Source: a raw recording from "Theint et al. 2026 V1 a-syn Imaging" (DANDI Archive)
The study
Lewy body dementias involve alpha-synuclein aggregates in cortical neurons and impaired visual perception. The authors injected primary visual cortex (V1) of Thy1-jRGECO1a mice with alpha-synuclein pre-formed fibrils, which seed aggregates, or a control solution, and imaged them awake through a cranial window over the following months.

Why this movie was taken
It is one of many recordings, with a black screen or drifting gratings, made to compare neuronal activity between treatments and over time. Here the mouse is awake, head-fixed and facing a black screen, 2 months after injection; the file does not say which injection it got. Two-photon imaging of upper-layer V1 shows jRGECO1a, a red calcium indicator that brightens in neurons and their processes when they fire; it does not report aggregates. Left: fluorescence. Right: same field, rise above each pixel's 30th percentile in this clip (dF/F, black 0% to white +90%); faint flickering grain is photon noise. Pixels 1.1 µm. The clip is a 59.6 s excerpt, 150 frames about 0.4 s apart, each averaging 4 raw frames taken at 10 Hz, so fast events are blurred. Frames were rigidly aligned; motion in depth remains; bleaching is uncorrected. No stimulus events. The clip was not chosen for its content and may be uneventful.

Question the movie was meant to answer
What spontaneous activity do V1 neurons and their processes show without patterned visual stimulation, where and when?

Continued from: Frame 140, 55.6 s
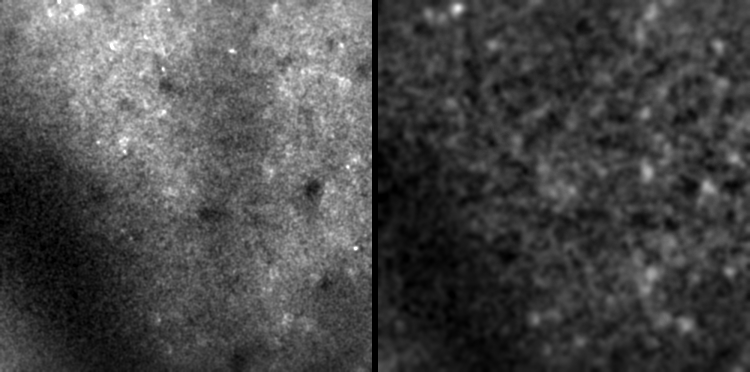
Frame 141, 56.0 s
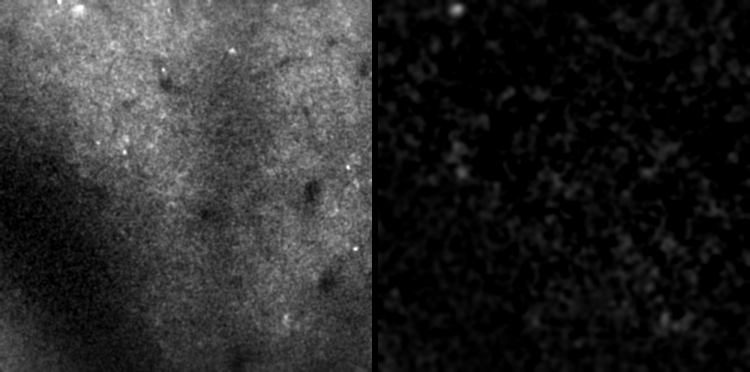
The mesh-wide rise lasts only one frame before the local network looks nearly silent again. Dendrites and axons across the field fall almost to baseline within 0.4 s, which calcium clearance allows if the input was brief, since in Thy1-jRGECO1a lines the signal halves in 0.11-0.18 s (PMC6181368). The resting-bright cluster beside the vessel shadow is again reduced to little more than puncta and the rings toward the opposite edge fade, so the tissue still lies away from its usual depth; a modest shift may add to the drop but need not cause it.

The compact body near the upper border is the exception, staying at more than half its signal in the same place as its surroundings go dark. Calcium lingering after a burst, or more likely continued firing, explains this. The mid-field neuron and the soma beside the dark gap keep only a trace and the small low bodies a faint residue, consistent with brief firing that ended with the mesh event.

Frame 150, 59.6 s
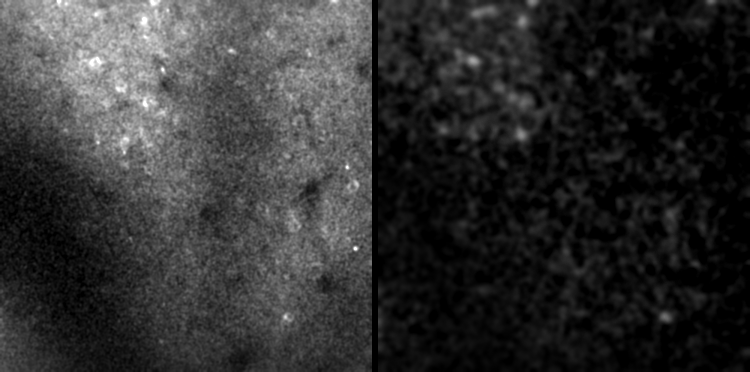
The local network leaves its lull with several seconds of staggered, mostly somatic firing, and the clip ends with activity concentrated in the mesh above the vessel shadow. The tissue first returns toward its usual depth at 56.4 s, bringing the resting-bright cluster beside the shadow back into section. A soma in that cluster then climbs above its usual level, peaks at 57.2 s, fades through 58.4 s and rises again at 59.2 s. Its return explains the first step, but the peak and the later rise are more likely two short bursts with calcium clearance between them. Its upper neighbours lead at 58.4 s, with a strand of signal that could be a process or adjoining cells. A ring-like soma beside a dark gap on the opposite side also stays raised from 57.2 to 58.4 s, favouring firing there.

By 59.6 s these cells have mostly faded, while weak signal spreads among several somata and the neuropil above the shadow, with little beyond it except one low soma. Shared local input could explain this regional rise, but newly sharp rings there mean uneven tissue movement may contribute.

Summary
Spiking opens voltage-gated calcium channels in upper-layer V1 neurons, and jRGECO1a brightens until the calcium is cleared; in Thy1-jRGECO1a lines the signal halves in 0.11-0.18 s (PMC6181368), so most bursts fade within one or two frames. With a black screen, activity presumably came from recurrent input and arousal or movement signals. One neuron near the lateral edge dominated the start: its calcium stayed high from 0 s, fell below +20% at 8.0 s, rebounded to about +70% at 8.8 s and neared background by 10.0 s. It later gave only short rises (17.6 and 26.4 s) and a weaker one at 42.8-44.4 s. The other neurons fired sparsely, in brief transients whose lead passed from cell to cell, separated by near-silent lulls (for example 20.8, 32.4 and 46.0 s). Scattered cells and neuropil rose together at 17.6 and 55.6 s, and more locally at 34.8 and 47.6 s. The tissue also moved in depth: it drifted over roughly the first 30 s, and briefer shifts near 26, 35.6, 37-38, 42 and 54-56 s took a resting-bright cluster out of section. These shifts did not track the rises and collapses of the mesh, which are therefore mostly neuropil signal. The clip ended with weak activity above the shadow.

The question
Largely answered for somata, partly for processes. Spontaneous somatic activity is clear: one prolonged elevation at the lateral edge (0 to about 9 s) and sparse brief bursts elsewhere, best supported by the joint peaks at 1.6 s, the shared activation at 17.6 s, single-cell bursts at 20.0, 32.0, 33.2 and 42.8 s, and the soma transients at 56.8-59.2 s. Field-wide neuropil activity is probable at 17.6, 54.4 and 55.6 s: the optical section changed little as the mesh rose, and the steady puncta did not brighten in proportion, which rules out a change in illumination. Motion may still add to single frames. One dendrite is a good candidate, a process that brightened with its soma at 18.0-18.4 s; a strand above a firing soma at 42.8 s is weaker. Single axons are not resolved. Tissue under the shadow is uninformative. With treatment unknown, this clip says nothing about alpha-synuclein effects.

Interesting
1. One neuron kept high calcium for about 8 s, then recovered after a last burst. With so fast an indicator this needs continued firing or slow calcium handling: sustained bursting, a non-pyramidal firing pattern, or transient hyperexcitability or stress. No cell was comparably elevated for longer than about 2.5 s in one clip from the same mouse a month earlier or one from another mouse. I am confident of the elevation and recovery, but not of the cause. Repeat imaging, targeted patch recording and later staining for cell type and phosphorylated alpha-synuclein would distinguish these.

2. Neuropil across the field rose and fell by 10-30% within 0.4 s, often with a few somata. Brief shared input to many processes is the likely cause. I am moderately sure, because depth and illumination were poor explanations, but behaviour was not recorded. Imaging faster with a pupil and running record, and a second, calcium-insensitive label, would test it. Neighbours beside the shadow, by contrast, were not one repeatedly co-active pair: different cells took part at 1.6, 11-15 and 33.6 s, and the 11-15 s pair was not correlated beyond chance over the clip.

3. Several puncta stayed bright when somatic rings disappeared (54.4 s) and showed little activity-linked change. They may be lysosomes holding indicator, as reported for jRGECO1a (PMC4846379, PMC6181368), or lipofuscin. I am fairly sure they persist, but their identity is a guess. Spectral imaging, unlabelled littermates and LAMP1 staining would identify them; comparing treatments would show whether seeding alters their number.

